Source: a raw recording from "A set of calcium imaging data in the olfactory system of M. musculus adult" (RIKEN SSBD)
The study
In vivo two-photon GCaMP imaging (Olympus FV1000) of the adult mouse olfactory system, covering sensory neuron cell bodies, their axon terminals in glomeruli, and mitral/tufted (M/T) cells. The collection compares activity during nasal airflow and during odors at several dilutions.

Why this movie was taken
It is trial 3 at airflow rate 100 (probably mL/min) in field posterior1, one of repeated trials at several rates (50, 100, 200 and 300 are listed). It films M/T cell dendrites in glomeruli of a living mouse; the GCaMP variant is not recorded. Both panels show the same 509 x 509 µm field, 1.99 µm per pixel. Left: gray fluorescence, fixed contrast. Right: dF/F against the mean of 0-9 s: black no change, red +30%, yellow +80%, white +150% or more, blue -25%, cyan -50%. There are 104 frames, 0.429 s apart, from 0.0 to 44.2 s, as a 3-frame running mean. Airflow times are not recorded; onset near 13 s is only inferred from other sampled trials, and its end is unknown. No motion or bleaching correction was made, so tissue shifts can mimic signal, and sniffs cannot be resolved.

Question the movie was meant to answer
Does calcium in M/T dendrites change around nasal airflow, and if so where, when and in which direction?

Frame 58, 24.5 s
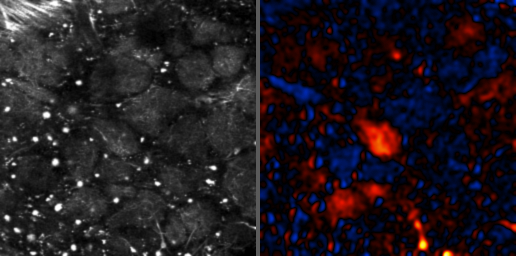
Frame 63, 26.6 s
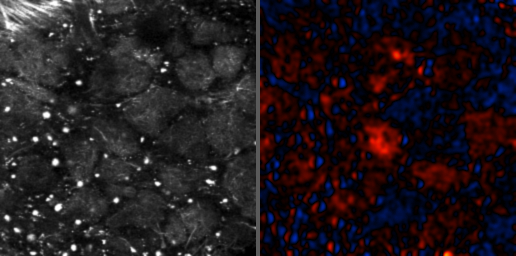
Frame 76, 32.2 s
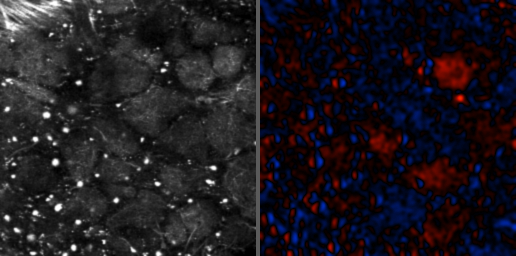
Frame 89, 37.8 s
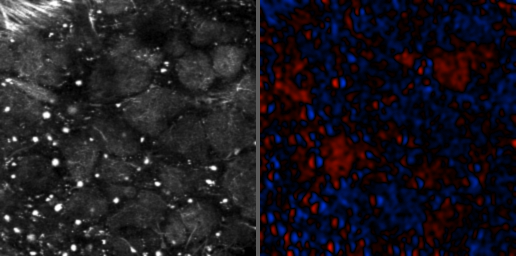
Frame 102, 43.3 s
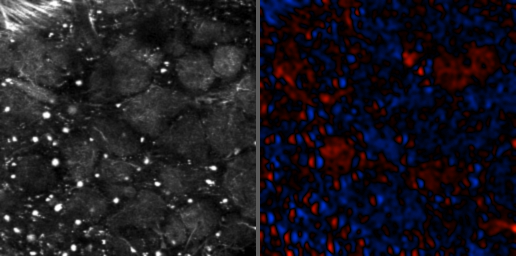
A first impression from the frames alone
Activity after the response looks partly like a negative afterimage of the airflow map. Seen: several tufts that were weakly driven or dipped during the response become the raised ones afterwards (round upper, the one below the right edge, left of the spindle), while two strongly driven ones (large central, lower pair right) stay at or below baseline. Exceptions are the spindle and the tuft below and right of it, which responded and are also raised later. Notes: the round-tuft and right-edge rises recur in repeats. Inference: withdrawal of lateral inhibition, or adaptation of driven tufts, could leave a complementary after-pattern that marks which glomeruli had been suppressed.

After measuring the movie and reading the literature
Some quiet glomeruli brighten after nasal airflow ends
After the response to a puff of air through a mouse's nose collapses, a few smell-processing units that had been hardly driven or slightly dimmed brighten in every one of six recordings, but the after-pattern is only loosely an inverse of the response, and recordings without air are missing.

The control that matters most, a trial without airflow, does not exist here, and the end of airflow is inferred from the collapse of the response near 24 s. Within that limit the observation is real. As the driven tufts fall, a few tufts that had been quiet or dimmed brighten. In the colour map the round upper tuft goes from -1.5% to +8-9%, the tuft left of the spindle from -3.8% to +5-7%, and the tuft below the right edge to +4% for about ten seconds. The first two rise in 6 of 6 movies both early and late; the third in 6 of 6 early but 1 of 6 late. The spindle, one of the reader's exceptions, is a slow decay.

This is not noise or drift. Late maps of different movies correlate at 0.60-0.93, half-rise times are 24-27 s against a 24.0 s half-fall of driven tufts, drift is under a pixel and puncta show no step. A 3-frame running mean cannot create a rise lasting 10-20 s.

Is it a negative afterimage? Loosely. Late level falls with early response across 24 regions (rho -0.59), in the 17 the reader did not name (-0.72), and across trials. Outline-free blocks give only -0.17 to -0.30 at rate 100 and nothing significant at 50. In the main movie 8 of 10 weak regions end raised against 3 of 14 driven ones; but at 300 it is 9 of 10 against 7 of 14 and at 50 only 4 of 10 against 3 of 14. Only the least driven sixth of blocks is clearly raised, and lower pair right is the one driven tuft down in 6 of 6 early and 5 of 6 late; large central is down in 2 and 1. An OFF response in a subset of weak tufts describes it better.

Cause is untested. Rebound from suppression fits the tuft left of the spindle, which dips and rises in 6 of 6, by -5, -7, -22% and +5, +10, +22% as flow grows. But dip and rise both grow with flow in only 2 of 10 weak regions, some rise in 5-6 of 6 movies without ever dipping, and some dip in 5-6 of 6 and rebound early in only 2-3. Offset-driven sensory input or resumed breathing is nearly as likely. Calcium cannot separate lateral inhibition from loss of input; one study favours the latter.

The source paper could not be read. OFF and rebound responses to odor are published for juxtaglomerular neurons (PMC3578271). What is left is the M/T, airflow, long-lasting spatial case, in one field. Next: no-air trials and varied flow durations with breathing recorded, and sensory terminals imaged in parallel.

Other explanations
1. Offset-driven sensory input (pressure change, retained odor) or resumed breathing reaching other receptors: explains rises without a dip and growth with flow in 8 of 10 weak regions; cannot be excluded without sniff traces or sensory-terminal imaging. About 35%. 
2. Adaptation or after-hyperpolarisation of driven tufts: fits lower pair right (down 6/6), but right edge and up-right, driven more, are down early in only 1/6 and 2/6. About 10% as a general rule. 
3. Slow decay of the evoked response: explains spindle, pair left and the small tuft between the pair (up 6/6 early, at most 1/6 late), not tufts at or below baseline at 16-23 s. 
4. Motion, focus, bleaching: in-plane drift at most 0.7 px; median puncta change stays within -3.1 to +5.0% with no matching step. At most 5% for the named rises. Focus change was tested only through puncta. Red/blue speckle at lower left in the late colour map fits drift of puncta. 
5. Blood-flow absorption: could darken driven tufts, does not readily brighten quiet ones; untested, about 5%. 
6. Display processing: the 3-frame running mean blurs timing by about 0.4 s and cannot make a 10-20 s rise; a shared 0-9 s baseline could bias the correlation negative or positive, but cross-trial pairing keeps it. Single optical plane, no projection. Stills show a subset of frames, but all 104 were used. Small: below 5%. 
7. Elapsed-time change unrelated to airflow: not excluded without no-air trials; unlikely given onset timing and flow dependence.

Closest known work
NEAREST, PMC3578271 (passages read): juxtaglomerular neurons in vivo show OFF responses to odor offset, and 4 of 7 odor-inhibited neurons rebounded above prestimulus rate. Same: OFF and post-inhibitory rebound in the glomerular layer. Left as new: M/T tufts, airflow, a 10-20 s repeatable spatial pattern. 
PMC8059884 (passages read): suppressive M/T calcium responses nearly always accompanied by reduced glutamate signal, little evidence for direct lateral inhibition. Differs: odor. 
PMC11908152 (passages read): more excitation drives more suppression in subsets of M/T glomeruli; no after-pattern in passages read. 
PMC6397952 (passages read): M/T cells signalling odor increments or decrements, like ON and OFF; spikes, odor steps. 
PMC3610170 (passages read): odor offset can give apparent M/T responses if sniff bursts occur; supports the breathing rival. 
PMC3027679 (passage read): airflow gives rat M/T cells respiration-related activity. 
PMC13116878 (passages read): stable glomerulus-specific basal map, partly airflow-driven. 
PMC4801895 (not opened): inhibition between M/T cells mapped by light.

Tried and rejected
A graded inverse map: rejected, late rise confined to the lowest sixth of blocks. Persistent undershoot of driven tufts in general: rejected, only lower pair right in 6/6 early and 5/6 late; the tuft between the pair is down late in 5/6 but up early in 6/6, and large central is down in 2/6 and 1/6. Dip-rebound relation among the 10 weak regions: not significant. Rebound always scaling with flow: rejected for round upper (+11 to +14% at all rates). Shared-baseline and reader-selection explanations: not supported. A sixth movie could not be opened; unlabelled folder other7 not counted.

